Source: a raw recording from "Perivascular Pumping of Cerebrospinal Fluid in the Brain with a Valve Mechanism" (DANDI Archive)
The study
The authors image penetrating branches of the middle cerebral artery in living mice by two-photon microscopy, at 0 and 100 µm depth, and ask how arterial wall motion could move cerebrospinal fluid along the spaces around these vessels. Air puffs to the whiskers are used to study the blood-flow response to neural activity.

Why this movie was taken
It is one of many similar recordings, collected across mice and at both depths; nobody picked it for what it shows, so it may be uneventful. Male C57BL/6JRj mouse 310, 104 days old, recording 9, upper plane (0 µm), cerebral cortex. One grayscale panel. FITC dye in the blood makes vessel lumens bright, so lumen width reports diameter; vessel walls and the surrounding fluid are not labelled. The round profile near the centre is the penetrating artery in cross-section; the other vessels are not identified. Baseline 0-30 s, air puffs 30-60 s (protocol timing), no stimulus 60-91 s. There are 180 frames, each averaging 30 raw frames (about 0.5 s), so heartbeat pulsation is not resolved. Contrast is fixed; motion and bleaching are not corrected. Scale is not recorded; the view may be rotated or mirrored.

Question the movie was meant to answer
Does the width of the artery's lumen change over the recording, and if so, when relative to the whisker stimulation?

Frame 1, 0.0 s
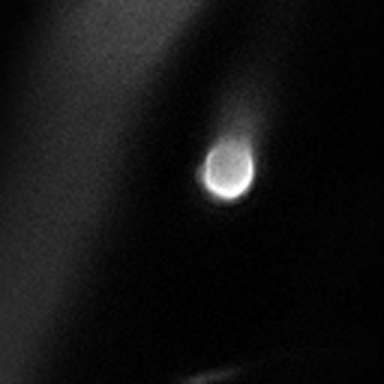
A penetrating branch of the middle cerebral artery carries blood from the brain surface down into the cortex. Its wall, unlabelled here, normally has an endothelial lining wrapped in ring-shaped smooth muscle, whose partial contraction sets lumen width and therefore resistance to flow. In other work, active neurons, interneurons and astrocytes release signals that relax this muscle within a second or two, and slower spontaneous vasomotion also changes calibre. Because cerebrospinal fluid lies along the outside of the wall, a widening artery could squeeze that space and a narrowing one could refill it. The whisker puffs, due at 30 s, test whether sensory activity drives such wall motion.

The artery is now at unstimulated baseline, with an open, perfused lumen. FITC plasma fills it, brightest along the margin and dimmer in the core, probably because red cells exclude dye and travel centrally, leaving a plasma-rich layer at the wall. The faint tail is probably the same artery bending out of the focal plane, so the lumen is cut slightly obliquely. The broad, dim band alongside may be a larger surface vessel out of focus. One frame gives a reference width but cannot reveal the muscle's tone.

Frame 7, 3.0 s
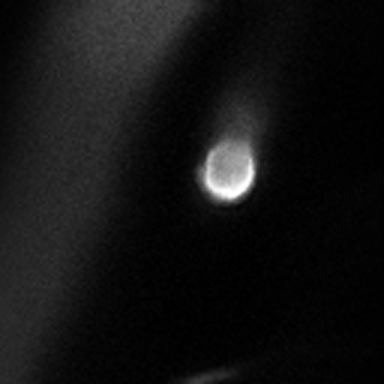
The artery holds its calibre through these first three seconds of rest. Its two side walls stay almost the same distance apart, and the slight widening at the end is no larger than the frame-to-frame jitter, so the smooth muscle shows no net contraction or relaxation that this recording can resolve. That is compatible with steady tone, in which muscle tension balances blood pressure, but slow vasomotion in other work takes roughly ten seconds per cycle, so this interval is too short to rule it out. Heartbeat-driven wall motion may be present but is averaged away.

The bright margin persists while the core's mottling varies, which fits a plasma-rich layer around flowing red cells, although noise could also produce the mottling. The margin stays thicker on the side away from the tail; a plasma layer alone should be more even, so the artery's slant through the focal plane probably contributes.

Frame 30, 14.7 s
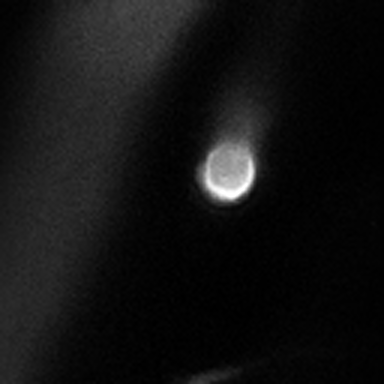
The artery keeps its resting calibre through almost 15 s of baseline, so its smooth muscle is probably holding a steady partial contraction against blood pressure. Its side walls stay the same distance apart, without a sustained drift or a clear widen-and-narrow cycle. This stretch is now about as long as one slow vasomotion cycle reported in other work, so a large oscillation is less likely here, though a small or slower one could still be hidden. With the wall this still, there is little calibre change to displace the surrounding fluid on this timescale.

The lumen looks slightly shorter on its tail side, but ring-shaped muscle should narrow the side walls too. A tiny shift in depth across the slanted artery explains this better than constriction. A faint bulge beside the margin persists throughout, so it is probably real perfused anatomy, perhaps a small branch or an out-of-focus part of the lumen.

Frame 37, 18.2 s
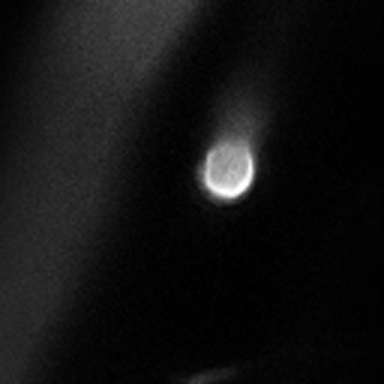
The artery still holds its resting calibre, so its smooth muscle gives no sign of a net change in tone before the whisker stimulus. The distance between its side walls at 18.2 s is at most marginally smaller than at 14.7 s, a difference within the frame-to-frame jitter, and no progressive narrowing leads up to it.

What changes slightly is the level at which the artery is cut. Its tail-side margin now blends more into the out-of-focus segment, while the opposite margin sits a little closer to the tail. The small vessel at the edge of the field also looks shorter and fainter. Separate vessels changing together fit a small movement of the brain relative to the focal plane, perhaps from breathing or a slight body movement, better than constriction of this artery. This strengthens the earlier depth-shift explanation, and means side-to-side width is a safer measure of muscle tone here than the lumen's length or area.

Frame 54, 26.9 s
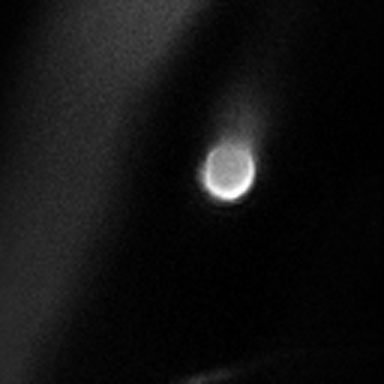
The artery reaches the end of its rest period with nearly the same calibre, so its smooth muscle has probably kept a steady tone through most of the baseline. The side walls are only about 1% farther apart at 26.9 s than at 18.2 s, and intermediate widths fluctuate by about as much, with no ramp. No spontaneous relaxation of useful size is therefore under way before the puffs are due at 30 s.

Both the far margin and the tail-side end of the lumen have moved slightly away from the tail, so the profile has shifted along the artery's slant without lengthening. A shift of both ends the same way, at constant width, fits the brain moving relative to the focal plane rather than muscle action, and it reverses the far-margin movement seen at 18.2 s. With about 27 s now seen, large vasomotion of roughly ten-second period looks unlikely here. This steady width is the reference for any whisker response.

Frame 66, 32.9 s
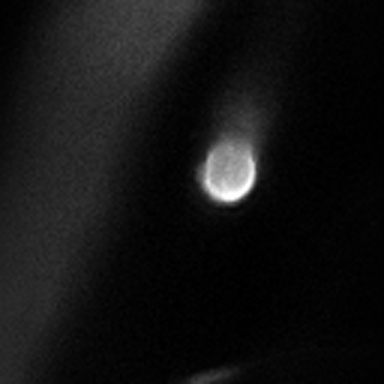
The artery may be just starting to relax, about 3 s after the scheduled puff onset. The side walls keep their resting separation until about 32.4 s. At 32.9 s the lumen is then roughly 2-3% wider, several times the scatter of the preceding seconds, although one frame cannot yet establish a trend. In other work, penetrating arteries often begin to widen within a second or two of whisker stimulation, so this would be a slightly late start if the puffs began on schedule. Whether the puffs activated this patch of cortex cannot be seen, because neurons are not labelled.

Before that, from about 29 s, the whole lumen had shifted slightly away from the bulge, with both side walls moving the same way and no change in width, and the small vessel at the field edge had brightened. Separate vessels changing together suggest brain movement around the scheduled puff onset, perhaps including a startle or body movement. At 32.9 s the far margin also moves away from the tail, which could be the lumen widening, further brain movement, or both.

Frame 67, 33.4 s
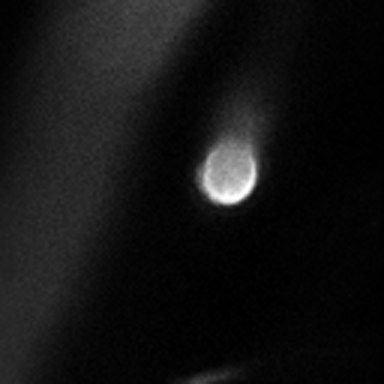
The artery is now widening beyond any baseline fluctuation, so its smooth muscle is probably relaxing about 3.4 s after the scheduled puff onset. The lumen is roughly 5% wider than at 32.9 s and 7-8% wider than at rest. Both side walls have moved outward, and the wall beside the faint bulge has closed in on it, while the bulge's outer edge moves less. Opposite movements of the two walls fit real dilation better than sideways brain movement.

The cut level has probably changed too: the far margin sits farther from the tail and its bright rim is thinner and more even. If the artery's calibre varies along its length, that shift could add to the apparent widening. The gain continues the small step at 32.9 s in the same direction, which favours a developing relaxation over a one-frame jolt, although persistence is still needed to exclude a startle-related displacement. If the dilation is real, the wall is pressing outward on the unlabelled fluid space.

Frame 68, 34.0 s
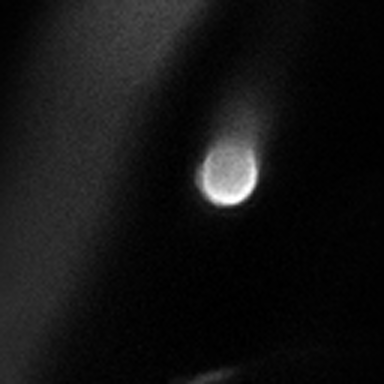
The artery keeps widening, so its smooth muscle is probably still relaxing about 4 s after the scheduled puff onset. The lumen is roughly 3% wider at 34.0 s than at 33.4 s, which puts it about 10% above its resting width, and both side walls have moved outward again. Three consecutive frames of growth in the same direction, with the two walls moving apart, make true dilation much more likely than a single-frame flicker or a sideways displacement.

The level of the cut is probably changing as well. The far margin and the tail-side end of the well-defined lumen both lie slightly farther from the tail, and ring muscle relaxing around a fixed lumen should not shift both ends the same way. A startle-related brain movement may therefore accompany the dilation and contribute to the apparent size, but it does not readily explain walls that separate progressively. The outward-moving wall should be displacing more of the unlabelled fluid around it.

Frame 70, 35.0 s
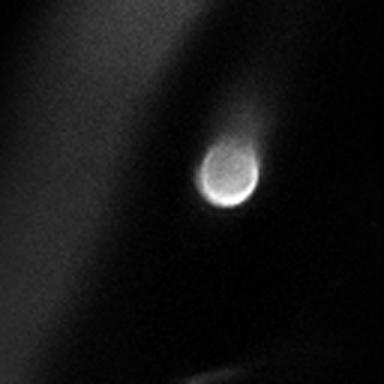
The artery continues to widen but more slowly, so its smooth muscle is probably nearing its greatest relaxation about 5 s after the scheduled puff onset. The lumen is roughly 3-4% wider at 35.0 s than at 34.0 s, about 14% above rest, and the gain in the second half of this interval is smaller than in the first. Both side walls move outward. The wall beside the bulge nearly closes the dark gap between them, while the bulge's outer edge shifts outward by less. That blending may exaggerate the width, but the opposite wall's displacement does not depend on it.

The broad vessel alongside changes too: its near edge has moved toward the artery since about 33 s. It may be widening as well, as surface arteries do in other work during evoked dilation (PMC8270975), or the tissue between may be shifting. The far margin moves farther from the tail and the edge vessel dims, so brain movement may still contribute.

The timing fits a whisker-evoked response, although arousal could also relax the muscle. The widening wall should press on the unlabelled fluid space, but fluid flow cannot be seen.

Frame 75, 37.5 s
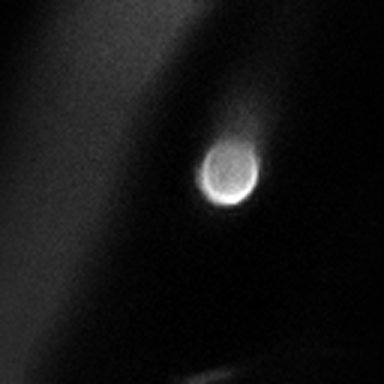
The artery reaches its widest at about 36 s and has begun to narrow, so its smooth muscle has probably passed its greatest relaxation about 6 s after the scheduled puff onset and is regaining tone. The lumen peaks roughly 15% above its resting width and is still about 12% above it at 37.5 s. Both side walls draw inward by similar amounts after the peak, and the bulge begins to stand out again. The loss continues frame after frame, so it looks like the start of recovery rather than jitter around a plateau.

A smooth rise over about three seconds followed by a gradual decline fits relaxing and recovering muscle better than a momentary startle displacement. The near edge of the broad neighbouring vessel also remains displaced toward the artery, so the change is not confined to one lumen. The edge vessel has brightened, so the level of the cut may still be changing. As the wall turns from outward to inward motion, it should stop pressing on the surrounding fluid space and begin to make room for refilling.

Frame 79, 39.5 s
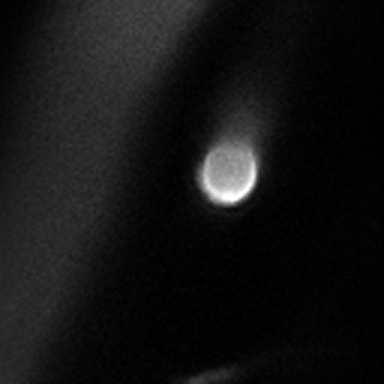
The artery is narrowing steadily, so its smooth muscle is probably regaining tone, although the puffs are scheduled to continue until 60 s. The lumen is roughly 3-4% narrower at 39.5 s than at 37.5 s and now about 8% above its resting width, so nearly half of the peak gain has gone. The loss accumulates frame by frame without levelling off. The wall opposite the bulge moves inward most clearly, while the wall beside the bulge draws in less.

This early fade is not what sustained stimulation usually produces. In awake mice, penetrating arterioles tend to dilate further as 30 s of whisker stimulation continues, with a late phase that depends partly on astrocytes (PMC9780254). Here the late drive may be weak, neurons may be adapting, or a brief arousal response may be ending. The far margin is also moving back toward the tail, as expected if the whole lumen shrinks, though a changing level of cut may contribute. The wall is withdrawing from the unlabelled fluid space, which could allow some refilling.

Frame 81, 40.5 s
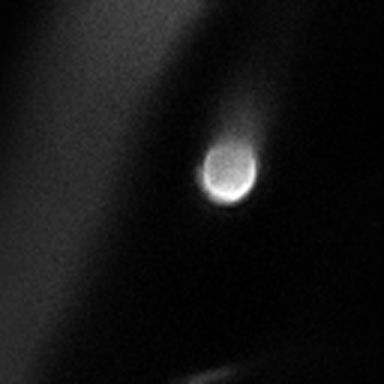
The artery continues to narrow at about the same pace, so its smooth muscle is probably still regaining tone about 10 s after the scheduled puff onset. The lumen is roughly 2% narrower at 40.5 s than at 39.5 s, in line with the preceding seconds, and stands about 5-6% above its resting width. More than half of the gain at the 36 s peak has therefore gone. Such a smooth decline gives no sign of a plateau, and argues against a sustained dilation being held by the continuing puffs.

Both side walls draw in a little. The far margin also moves toward the tail and its rim thickens, while the tail-side margin blends further into the out-of-focus segment. Shrinkage of the whole lumen can explain the far margin, but brain movement changing the level of the oblique cut may add to it. The slow inward movement of the wall should leave slightly more room for the surrounding fluid.

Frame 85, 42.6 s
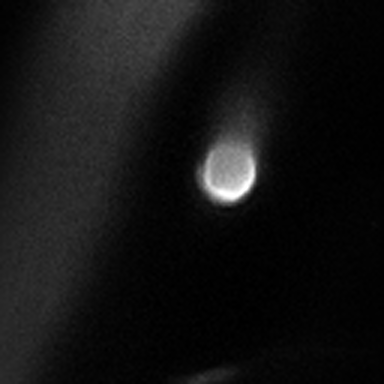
The artery keeps narrowing, so its smooth muscle is probably regaining most of its resting tone about 11-13 s after the scheduled puff onset, while puffs should still be running. The lumen is roughly 3% narrower at 42.6 s than at 40.5 s, lost in small, nearly even steps, and is only about 3% above its resting width. Both side walls draw inward by similar amounts, and the dark gap beside the bulge reopens, which fits constriction toward rest better than sideways movement.

The decline has now run without a break since about 36 s, which makes a single, short-lived dilation more likely than an early peak followed by a sustained response. The near edge of the broad neighbouring vessel is also drifting back from the artery, so both vessels share the recovery. The bright rim looks thicker and the edge vessel dims, so a shifting level of cut may contribute. Such slow wall withdrawal would leave only slightly more room for surrounding fluid.

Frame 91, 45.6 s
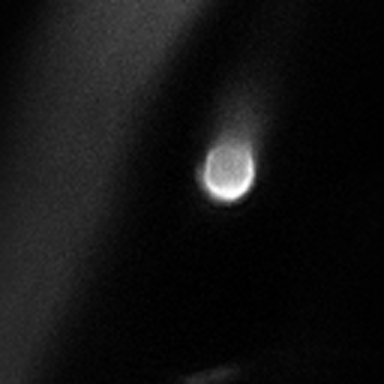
The artery returns to its resting width by about 45 s, so its smooth muscle has probably recovered its earlier tone some 15 s after the scheduled puff onset, with puffs due to continue for another 15 s. The lumen loses its last 3% between 42.6 and 45.6 s, slowly at first and then faster after 44.6 s. The wall opposite the bulge draws inward most, while the wall beside the bulge moves only slightly. The whole episode of dilation has lasted about 12 s, rising over three seconds and falling over about nine.

A dilation that ends well before the stimulus leaves no room for a large sustained response in this artery. Slow recovery after a faster rise is typical of smooth muscle regaining tone. The far margin sits closer to the tail with a thicker rim, and the out-of-focus segment is slightly brighter, so a changing level of cut may contribute to the last, mostly one-sided narrowing. With the wall back at rest, it should displace little further fluid.

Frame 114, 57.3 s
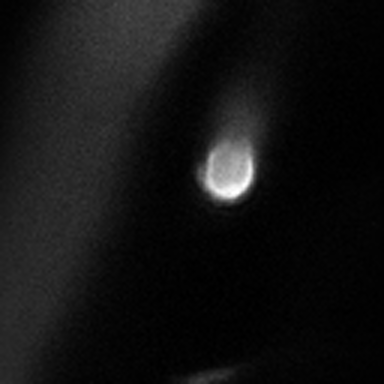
The artery slips slightly below its resting width, so its smooth muscle has probably gained a little more tone than it had at baseline while puffs should still be running. The lumen is about 1-2% below rest by 50 s and about 4% below it from 54 to 58 s, the clearest step coming between 53 and 55 s. The wall beside the bulge draws in over the whole interval, reopening the dark gap, and the opposite wall draws in mainly in that later step. Opposite movements of the two walls favour real, small constriction.

This is several times the baseline scatter, so it may be an undershoot following the dilation, although slow vasomotion or adaptation could also lower the width. It fits a brief early dilation rather than one sustained through stimulation. Fading neural drive, vascular adaptation or the end of an arousal response could each explain the missing late phase.

The tail-side margin again blends into the out-of-focus segment, so a changing cut level may contribute. Any wall withdrawal is slow and small, leaving little extra room for the surrounding fluid.

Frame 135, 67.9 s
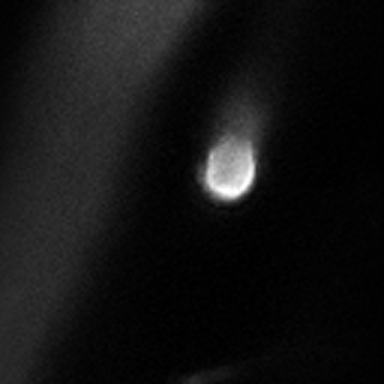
The artery shows no clear response to the puffs ending, so its smooth muscle is probably fluctuating slightly around a tone a little above rest. The lumen widens by about 2% between 58 and 61 s, then drifts back, and by 67.9 s it is within about 1% of its width at 57.3 s and still 3-4% below the pre-puff width. Because the small gain begins shortly before the scheduled end at 60 s and does not last, it cannot be tied to stimulus offset.

Over the interval the wall opposite the bulge moves outward while the wall beside the bulge moves inward, so the lumen has mainly shifted sideways, away from the bulge, without changing width. The tail-side end of the lumen extends and the edge vessel is abruptly fainter at about 67.5 s. These changes fit brain movement through the oblique cut better than muscle action. Little surrounding fluid should be displaced by calibre change here.

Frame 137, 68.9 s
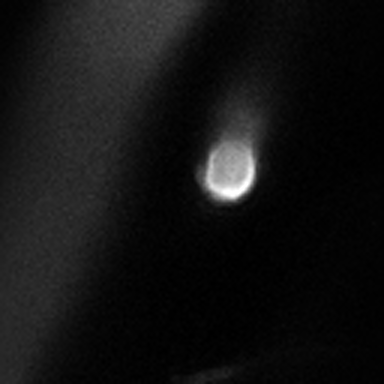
The artery keeps its calibre over this second, so its smooth muscle shows no resolvable change in tone about 8-9 s after the puffs were due to end. Both side walls stay in place to within about 1%, leaving the lumen a few percent narrower than before the puffs.

What changes is the level at which the artery is cut. The tail-side end of the lumen retreats toward the core by 68.4 s and stays there, leaving a rounder profile, while the far margin hardly moves and its rim becomes slightly thicker. The bulge stands out more clearly, and the edge vessel changes in outline but stays faint. Ring muscle contracting should draw in the side walls too, so a small movement of the brain along the slanted artery is more likely. This largely reverses the tail-side extension in the last note, supporting its brain-movement reading. With the side walls still, little surrounding fluid should be displaced by calibre change.

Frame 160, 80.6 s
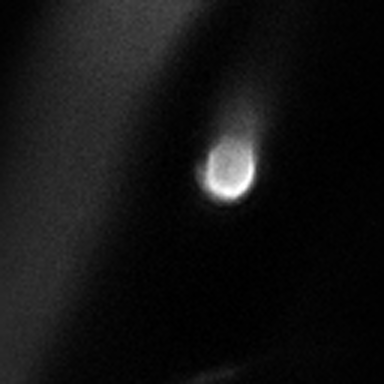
The artery keeps a nearly steady calibre until about 76 s, then looks roughly 3% wider from 77 to 80 s, about 17-20 s after the puffs were due to end. The apparent gain is already fading by 80.6 s. It comes almost entirely from the bulge side: the boundary there moves outward and the bulge itself brightens strongly, while the opposite wall stays still. Relaxing ring muscle should move both walls, so this is more likely a change in the level of the cut that brings the bulge into better focus than a real dilation. It resembles the stimulus-period dilation in neither size nor shape, which leaves that episode as the recording's clearest muscle response.

The tail-side end of the lumen opens again into the out-of-focus segment, mostly after about 75 s, and the edge vessel stays faint and changes outline, so the brain is probably still drifting through the focal plane. Calibre change should displace little surrounding fluid here, although unresolved heartbeat pulsation could still move some.

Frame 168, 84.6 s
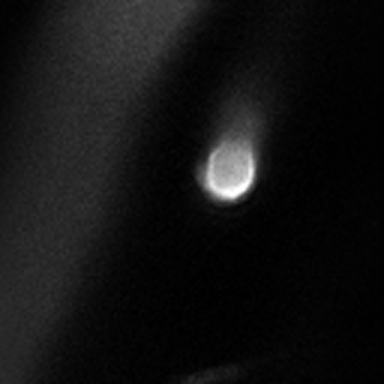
The artery loses the small apparent widening of the last seconds, and its smooth muscle is probably still at steady tone about 21-25 s after the puffs were due to end. The lumen is about 2% narrower at 84.6 s than at 80.6 s. Again only the boundary beside the bulge moves, now inward, and the bulge dims, while the opposite wall stays in place. One-sided movement together with a fading bulge fits the level of the cut returning better than constriction, and supports the same reading of the preceding widening.

Other small changes also fit movement of the brain through the focal plane. The tail-side end of the lumen draws back slightly toward the core and the edge vessel becomes broader in outline, while the artery's far margin barely moves. Contracting ring muscle would not explain a simultaneous change in a separate vessel. The wall is therefore probably displacing almost no surrounding fluid through slow calibre change.

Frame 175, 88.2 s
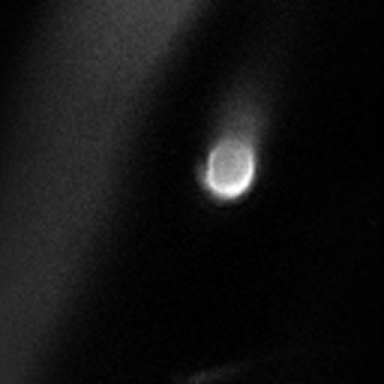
The artery narrows very slightly through this stretch, but mostly on one side, so its smooth muscle is probably near steady tone about 28 s after the puffs were due to end. The side walls are about 1-2% closer at 88.2 s than at 84.6 s, mostly from a slight inward shift beside the bulge. The lumen now stands about 5% below its width before the puffs. Since the opposite wall is near its original place, this slow deficit could be mild constriction, drift of the oblique cut, or both.

Both ends of the lumen shift slightly toward the tail: the far margin draws back a little while the tail-side end extends and looks more rounded. The edge vessel flickers between frames and is thin and faint at 88.2 s. Constricting ring muscle would not move both ends the same way, so the brain has probably moved slightly, sideways or in depth. Slow calibre change should still displace almost no surrounding fluid, and the dilation early in the puff period remains the only clear candidate response.

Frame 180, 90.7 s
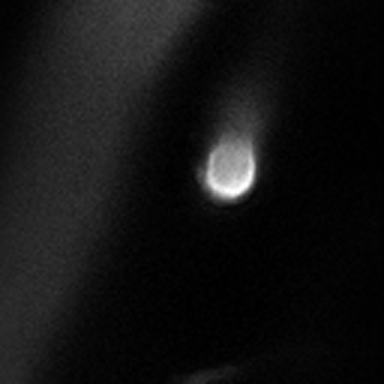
The artery ends the recording at nearly the calibre it had at 88.2 s, so its smooth muscle is probably at steady tone about 30 s after the puffs were due to end. The side walls move apart by no more than about 1%, within jitter, and the lumen finishes about 5% narrower than before the puffs. That deficit lies almost wholly on the bulge side, so slow brain drift across the oblique cut may explain much of it.

The tail-side margin loses its rounded outline and opens into the out-of-focus segment, and the edge vessel broadens. These changes again fit brain movement.

Over the whole recording, the clearest calibre change is a smooth dilation that begins at about 33 s, peaks near 36 s at roughly 15% above rest and is gone by about 45 s, while puffs should still have been running. A rise and fall with both walls moving oppositely is hard to explain by a depth shift alone. The timing fits a transient response to the puffs, but arousal or spontaneous vasomotion could also produce it, and one trial cannot separate them. Any slow displacement of surrounding fluid would have been greatest then, though fluid was not imaged.

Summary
A penetrating artery sets its calibre by how strongly ring-shaped smooth muscle contracts against blood pressure. Relaxation widens the lumen, lowers resistance and presses on the fluid space outside. This artery kept its width within about 1-2% through baseline and up to 32.4 s. It then widened from 32.9 s, reached about 15% above rest at 36 s, and narrowed smoothly without a plateau: about 8% above rest at 39.5 s, 3% at 42.6 s and back to rest by about 45 s. Both side walls moved outward and then inward, so smooth muscle probably relaxed and recovered. The lumen slipped to about 4% below rest at 54-58 s while puffs were still scheduled. It stayed a few percent below rest to the end, apart from a brief one-sided widening at 77-80 s that was probably a shift of the cut. The later deficit lies mostly on the bulge side, so brain drift may contribute. Neither muscle activity nor fluid was imaged.

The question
Largely answered. The lumen does change width: it widens from about 3 s after the scheduled puff onset, peaks at about 6 s, and is back at rest about 15 s before the puffs are due to end. No clear change follows the scheduled end at 60 s. Two other recordings of the same mouse, at 0 and 100 µm, also begin to widen at 32-33 s, peak near 34.5 s and lose most of the gain by about 45 s. That repeated timing makes chance vasomotion or a one-off depth shift unlikely and favours a response to the puffs. It does not separate whisker-driven neurovascular coupling from startle or arousal, since neither neurons nor behaviour were recorded. Another mouse dilated spontaneously at about 19 s, before any puff, so a single trial alone could mislead.

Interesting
1. The dilation faded while puffs should have continued. In awake mice, arteriole dilation usually grows through 30 s of whisker stimulation, with an astrocyte-dependent late phase (PMC9780254). Here neurons may adapt, the late phase may be missing, or the early peak may reflect arousal. The fading is fairly certain, its cause unknown. Neuronal and astrocyte calcium imaging, pupil tracking and sham puffs would separate these.

2. The broad neighbouring vessel moved its near edge toward the artery over the same seconds, and withdrew as the artery recovered. It may be a surface artery dilating too, or the tissue between may shift. The edge movement is fairly certain, its meaning is not, because the vessel is out of focus. Imaging it in its own plane would test this.

3. During dilation the artery's wall moved outward more than the outer edge of the small bulge, narrowing the gap between them. If the bulge is a branch or neighbouring vessel, expansion could compress any fluid space unevenly around the artery. The narrowing is fairly likely, though blur could exaggerate it, and fluid compression is a guess. Depth stacks with labelled walls and fluid would test this.

